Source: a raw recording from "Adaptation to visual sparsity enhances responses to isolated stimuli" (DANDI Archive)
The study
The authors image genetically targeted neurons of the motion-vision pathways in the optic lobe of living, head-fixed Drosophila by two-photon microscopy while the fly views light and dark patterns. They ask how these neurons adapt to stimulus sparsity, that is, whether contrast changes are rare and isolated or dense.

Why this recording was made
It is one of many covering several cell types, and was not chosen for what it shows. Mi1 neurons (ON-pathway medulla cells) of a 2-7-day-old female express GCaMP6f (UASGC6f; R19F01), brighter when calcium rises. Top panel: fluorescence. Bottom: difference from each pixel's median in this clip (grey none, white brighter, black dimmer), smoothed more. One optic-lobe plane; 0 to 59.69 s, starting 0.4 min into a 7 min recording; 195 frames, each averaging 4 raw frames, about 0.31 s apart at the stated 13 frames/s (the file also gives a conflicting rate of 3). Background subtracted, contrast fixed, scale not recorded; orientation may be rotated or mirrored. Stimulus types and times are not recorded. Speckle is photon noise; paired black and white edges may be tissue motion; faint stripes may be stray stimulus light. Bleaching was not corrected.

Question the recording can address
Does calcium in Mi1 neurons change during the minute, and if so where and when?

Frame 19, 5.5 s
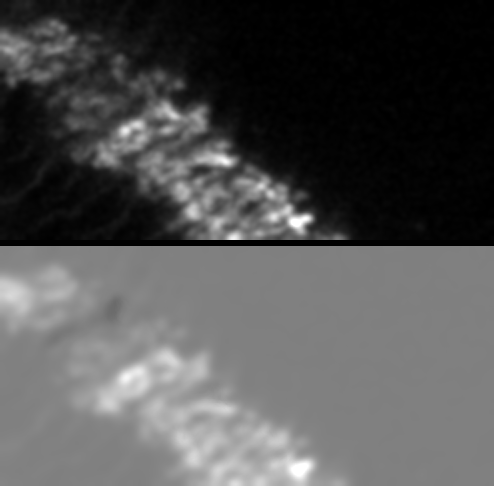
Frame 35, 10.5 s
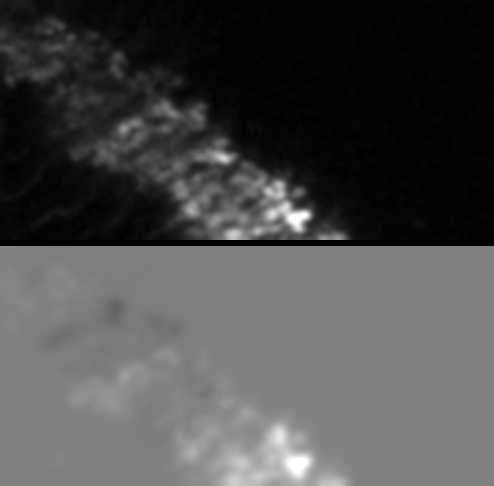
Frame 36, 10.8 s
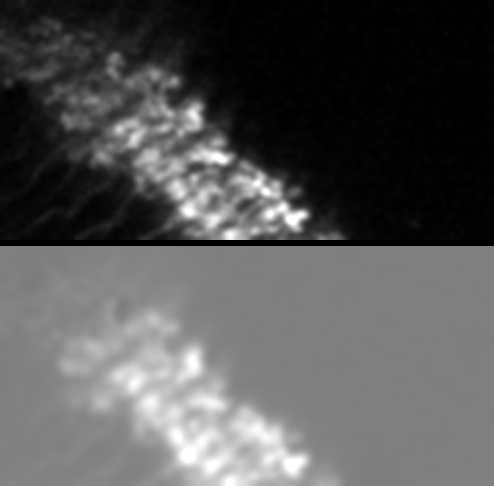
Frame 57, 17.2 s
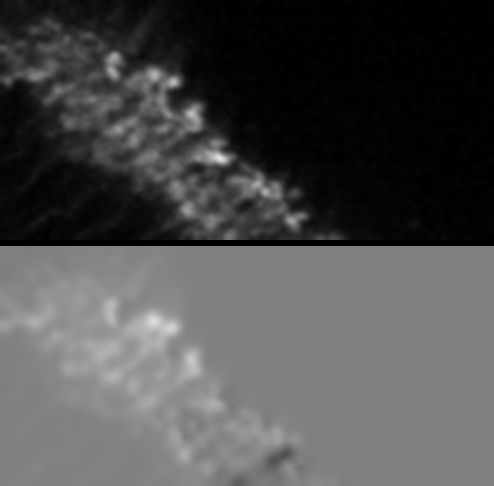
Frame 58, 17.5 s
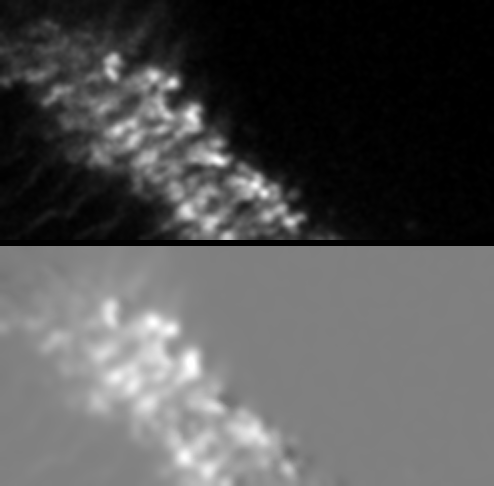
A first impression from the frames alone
One probable Mi1 column swings both below and above its neighbours and appears to be left out of early waves. Seen: the outer swelling and a streak at the inner swelling's place are selectively dark at about 6.8, 10.5 and 13.5 s, when most neighbours are near or above median. The same pair is selectively bright at 44.3-45.8 s and 50.8-51.4 s. At 4.9 s it lies in a gap between responding groups and at 10.8 s it stays dim, yet the outer swelling is strongly bright at 36.0 and 42.5 s. The earlier notes treat the dark spot and the bright pair separately; they look like the same structure. Inference: this cell may hold a tonic calcium level that can be pushed down as well as up by its own local input, and the low state may block or offset a passing wave. Bidirectional single-column change is expected if Mi1 has tonic activity, but exclusion from a wave is less obvious.

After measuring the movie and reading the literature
One visual column brightens and dims by itself
In one fly's visual brain, a column of Mi1 nerve-cell fluorescence brightens and dims along its whole depth separately from its neighbours, as nearly all columns in that recording do; its dim phases may be just a return to a resting floor, and it is not left out of the waves that sweep the tissue.

The tests that matter most came out against the first reader's interpretation or cannot be run. The column answers 9 of 9 waves, so it is not left out. Its level before a wave does not predict the peak, though nine waves could hide a weak link. Being pushed below rest is not shown. Eleven troughs return to about the same level, -0.37 with SD 0.05, and the quiet trace is skewed upward in 21 of 21 regions, which fits a cell falling back to a floor. Stimulus times and a structural channel do not exist here, so cause and axial focus are untested.

What holds is the anatomy. Mi1 neurons run through the depth of the medulla, one per column. The dark spot and the bright pair are one such stripe: seeds at either swelling pick out the same thin column, with the process between and the fibre leaving the inner end. The swellings correlate at 0.97, and 0.84 in below-median frames alone. Fixed boxes drawn without clustering give 0.97, and circularly shifted traces never exceed 0.39. The column is 30-50% below its median at 6.8, 10.5 and 13.5 s and 40-90% above at 44.3, 45.8 and 51.1 s, while the ring around it is within 25% at those times. It is not fully selective: one other region is dark at each early time and six others are bright at 44.3 s.

Could processing have made this? Each frame averages four raw frames, which blurs timing below 0.3 s and explains part of the apparent absence at 10.8 s, but cannot create seconds-long changes in one column. Background subtraction is one number per frame and cannot single out a column. The median baseline does create the label below: against a low baseline the dark frames are near zero. Values are the same without registration.

The behaviour is common. Twenty of 21 regions in this clip depart from the median both ways, as do 17 of 20 in one of two other Mi1 movies; the other, poorly registered, has none, and L1 has none. No claim is made for Mi1 beyond these two flies.

One oddity remains: the column's peaks rank lowest of 21 in waves 1 and 2. The lag across columns reverses between those waves, so a changing sweep or surround is the likelier reason, but this is inferred. The nearest paper opened, PMC13211874, gives single Mi1 cells a localised fast ON and slow OFF receptive field. Against that background, this is a clear single-column example, ordinary in kind.

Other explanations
Rivals answer different questions and are not exclusive.
1. Spontaneous single-column fluctuation instead of vision, about 30%. For: seconds-long idiosyncratic episodes, marginal synchrony. Against: no decisive test without a stimulus log.
2. Active suppression below a tonic level, about 35%. For: dips after strong responses and literature on Mi1 inhibition. Against: 11 troughs share a level and skew is positive in 21 of 21 regions. A saturating or clamped low calcium level would look the same.
3. Low state blocks a wave, about 4%. For: waves 1 and 2 are the two lowest ranks. Against: 9 of 9 waves answered, no correlation with prior level, wave 7 counterexample. Across regions peak and prior level correlate positively (0.42; double-centred 0.36), but peak includes prior level, so this says nothing on gain.
4. Stimulus position, direction, contrast or adaptation explains the small early peaks, about 75%. For: lags reverse and amplitudes vary in all columns. Against: stimulus unknown.
5. Motion or focus, about 4%. For: shifts of 1-2 px in waves, no structural channel. Against; neighbours do not move with it. Purely axial shift cannot be measured here.
6. Neighbour bleed-through, under 5%: departs from its ring both ways.

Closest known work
Nearest: PMC13211874 (opened in passages). Same: single Mi1 cells, GCaMP6f, two-photon, localised receptive field with fast ON and slow OFF subfields, ON transient then plateau, return to baseline at light offset. Differs: averaged responses to known stimuli, and a C2 block; no column-by-column traces of this kind in the passages read.
PMC6079023 (opened in passages). Same: states that Mi1 hyperpolarises when light decreases; L1 activation lowers Mi1 calcium. Differs: ex vivo optogenetics with an inverse indicator.
PMC10256145 (opened in passages). Same: Mi1 GCaMP6f response size falls with surround contrast, a possible reason for small wave peaks. Differs: centre steps in M10.
PMC8371135 (opened in passages): two-signed ON/OFF calcium in Tm9 and CT1, not Mi1.
Left as new: only this example, and two low-ranking early wave peaks of unknown cause.

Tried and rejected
Wave exclusion: rejected, 9 of 9 answered. Prior level as gate: no support, n=9. Uniqueness: rejected, 20 of 21 regions. Bidirectional about rest: not shown, troughs look like a floor. Clustering circularity: tested with fixed boxes and circular shifts, correlation survives. Registration as cause: values unchanged without it. Phase correlation failed for a library reason, replaced by NCC; one script failed on a type error and was rerun. Global stimulus-update times: inconclusive. Axial focus: cannot be tested, no structural channel.

